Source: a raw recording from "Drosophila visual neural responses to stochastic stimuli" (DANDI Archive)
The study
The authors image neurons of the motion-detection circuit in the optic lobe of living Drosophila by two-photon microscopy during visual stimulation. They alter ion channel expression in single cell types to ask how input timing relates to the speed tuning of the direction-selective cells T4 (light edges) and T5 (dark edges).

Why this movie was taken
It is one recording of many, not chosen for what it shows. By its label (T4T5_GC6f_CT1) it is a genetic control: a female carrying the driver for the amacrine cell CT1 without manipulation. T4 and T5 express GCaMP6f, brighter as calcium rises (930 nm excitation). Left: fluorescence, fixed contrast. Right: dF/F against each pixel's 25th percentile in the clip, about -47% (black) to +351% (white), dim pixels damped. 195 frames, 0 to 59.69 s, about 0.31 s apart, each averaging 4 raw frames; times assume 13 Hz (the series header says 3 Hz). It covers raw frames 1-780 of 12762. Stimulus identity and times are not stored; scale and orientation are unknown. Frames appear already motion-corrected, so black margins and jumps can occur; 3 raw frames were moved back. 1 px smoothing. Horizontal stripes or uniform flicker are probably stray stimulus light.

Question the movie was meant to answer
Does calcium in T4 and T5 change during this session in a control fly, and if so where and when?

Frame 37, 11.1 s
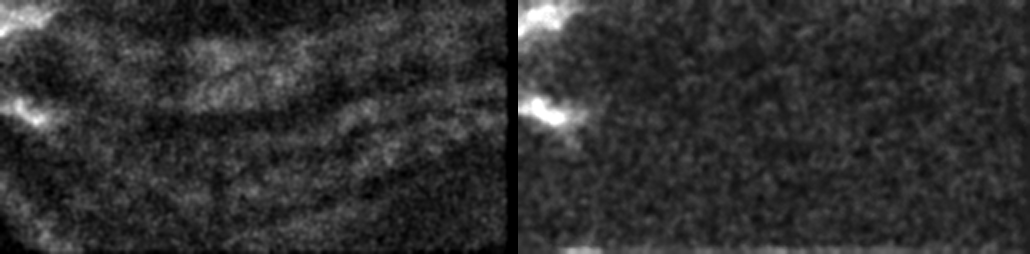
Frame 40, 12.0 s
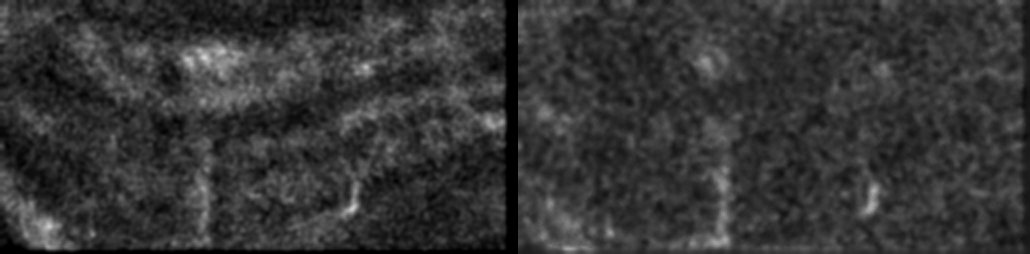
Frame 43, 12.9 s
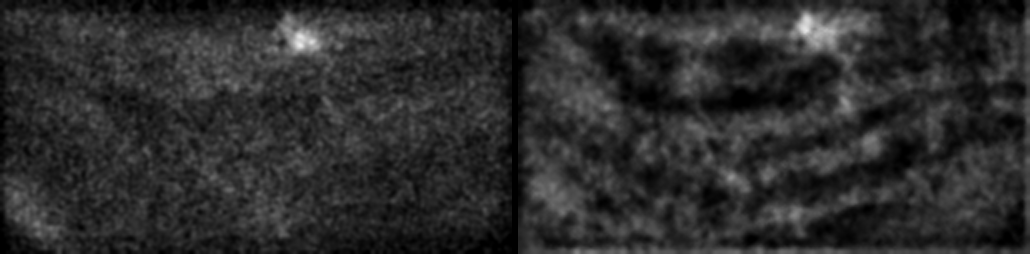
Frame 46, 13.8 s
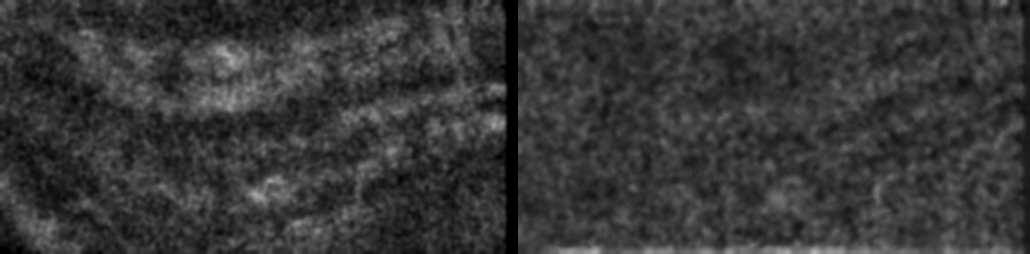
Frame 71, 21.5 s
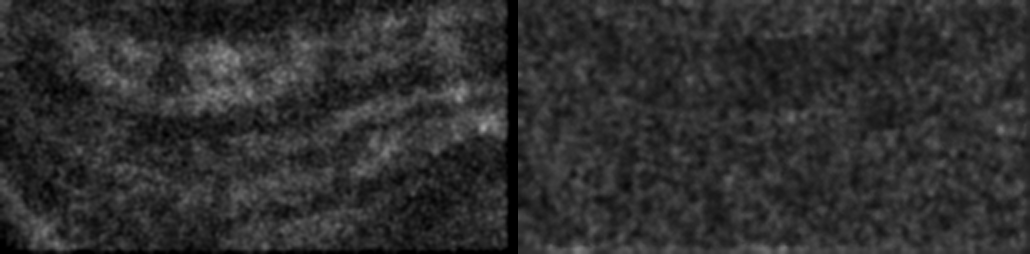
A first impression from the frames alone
The strongest burst occurs in only one of three cycles, while the end cluster responds in all three. Seen: the end neurites become active near 7.7, 32.3 and 56.3 s. The central cluster saturates at 34.5-34.8 s, but at the corresponding moments one cycle earlier (about 10.2 s) and later (about 58.8 s) the middle of the band shows at most a weak spot. Notes: two same-genotype flies also have their largest response at 34.5 s. Inference: the stimulus probably shares slow brightness changes between cycles but differs in local content, so the whole movie is not a simple repeat. History-dependent gain or a small depth shift could also vary the central response, but the shared timing in other flies favours stimulus content.

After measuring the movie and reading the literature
Motion cells' burst differs between light cycles
A patch of motion-detecting nerve cells in one fly bursts in one of the two fully recorded brightening periods, most simply because the moving picture differed between them, though what was shown is not stored and the idea that its direction changed is only partly backed by the other flies.

The test that would settle this, comparing the display frames of each cycle, cannot be run: the stimulus is not stored, the paper could not be opened, and the clip holds only two complete brightenings. A second test, whether activation sweeps the tissue in opposite order in the two, came out against my reading in the main movie.

What is seen, in one fly: a central patch of T4/T5 processes bursts at 34.5 s (z 27.6, about half its pixels saturated) in one of two full brightenings, and is flat at the reader's fold points, 10.2 and 58.8 s. An upper-left spot responds in all three, at 7.7, 32.6 and 56.3 s. 'One of three' is too strong, because the clip ends with the third brightening about half complete, and two frames late in the first are lost to movement. The patch also fires at 47.1 s, as the light dims, and the sublayer above it at 24.9 s, in the previous dimming.

Could processing have made it? Averaging four raw frames cannot create the burst, although fixed contrast clips its height. Excerpting does matter, since it produced the missing third cycle. Motion correction fails at frames 43-44 but not at the frames compared. There is no depth projection.

What it means is inference. The slow light is shared by six of six flies. The largest response falls at 34.5 s in all three CT1 flies, though in one 12.6 s is nearly equal, and the other three flies peak elsewhere. Activity sits mostly in the brightness ramps in six of six flies, but this beats a time-shift null in only one. Stimulus content differing between cycles is therefore likely (0.85) but unproven.

A natural specific form is light and dark edges whose direction changes, since T4 and T5 layers each prefer one direction and comparable sessions begin with four-direction edges. One fly, rec_15982676, fits well: order reverses between brightenings (rho -0.85) and agrees within a cycle (0.49, 0.73). Against it, the main movie keeps the same order (rho +0.60) and disagrees within cycle 1 (-0.48); rec_15983244 is positive or null; three flies are weak or depend on threshold. Map similarity favours polarity over cycle in most other flies, and the upper-left spot always starts early. My earlier three-of-five count used components picked after the fact. I hold the direction reading at 0.5.

Nothing here needs new biology.

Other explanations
1. History-dependent gain or adaptation in the fly (0.07). For: two full cycles in one fly; stimulus unknown. Against: 34.5 s is the largest response in 3 of 3 CT1 flies. Not directly tested.
2. Movement hiding a cycle-1 response (0.05 as main cause). For: frames 43-44 are lost late in brightening 1. Against: frames 33-34, 40-42, 113-115 and 192 are registered to about 3 px.
3. Identical stimulus with random response (0.02). Against: shared 34.5 s timing in 3 of 3 CT1 flies.
4. Stray light or display scaling (0.01). Against: light is broad and smooth; the burst is a local patch with neurites.
5. Within stimulus content (0.85): edges changing direction 0.5; other moving or stochastic patterns 0.35.

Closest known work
Nearest opened: PMC13211874 (passages). T4/T5 recordings always start with ON and OFF edges moving in four directions at 20 deg/s, used to pick terminals. Same: the kind of stimulus inferred here. Differs: another study, stimulus known.
PMC7069908 (opened): review; each lobula plate layer encodes a different direction, T4 prefers ON and T5 OFF edges. Differs: known stimuli, measured tuning.
PMC5047565 (opened): maps of T4/T5 terminals for four directions. Differs: gratings.
PMC5582866 (abstract only): four subtypes of T4 and T5, one per cardinal direction.
Left as new: nothing in biology; only the description of this recording.

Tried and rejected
A reversed sweep as a general rule: the selected component fits gave 3 of 5 other flies, but the unselected tile test left 1 strong case and the main movie against it, so the claim was narrowed. Same-cycle map similarity as a general rule: not consistent. Ramp confinement: consistent in size in 6 of 6 flies but significant in 1 of 6. Exact 24.3 s folding: light repeats near 24.6-24.9 s. Whole-frame gradients mix layers. First registration failed on a library argument, rerun in a check. Not run: folding all 12762 raw frames, which are not available here.

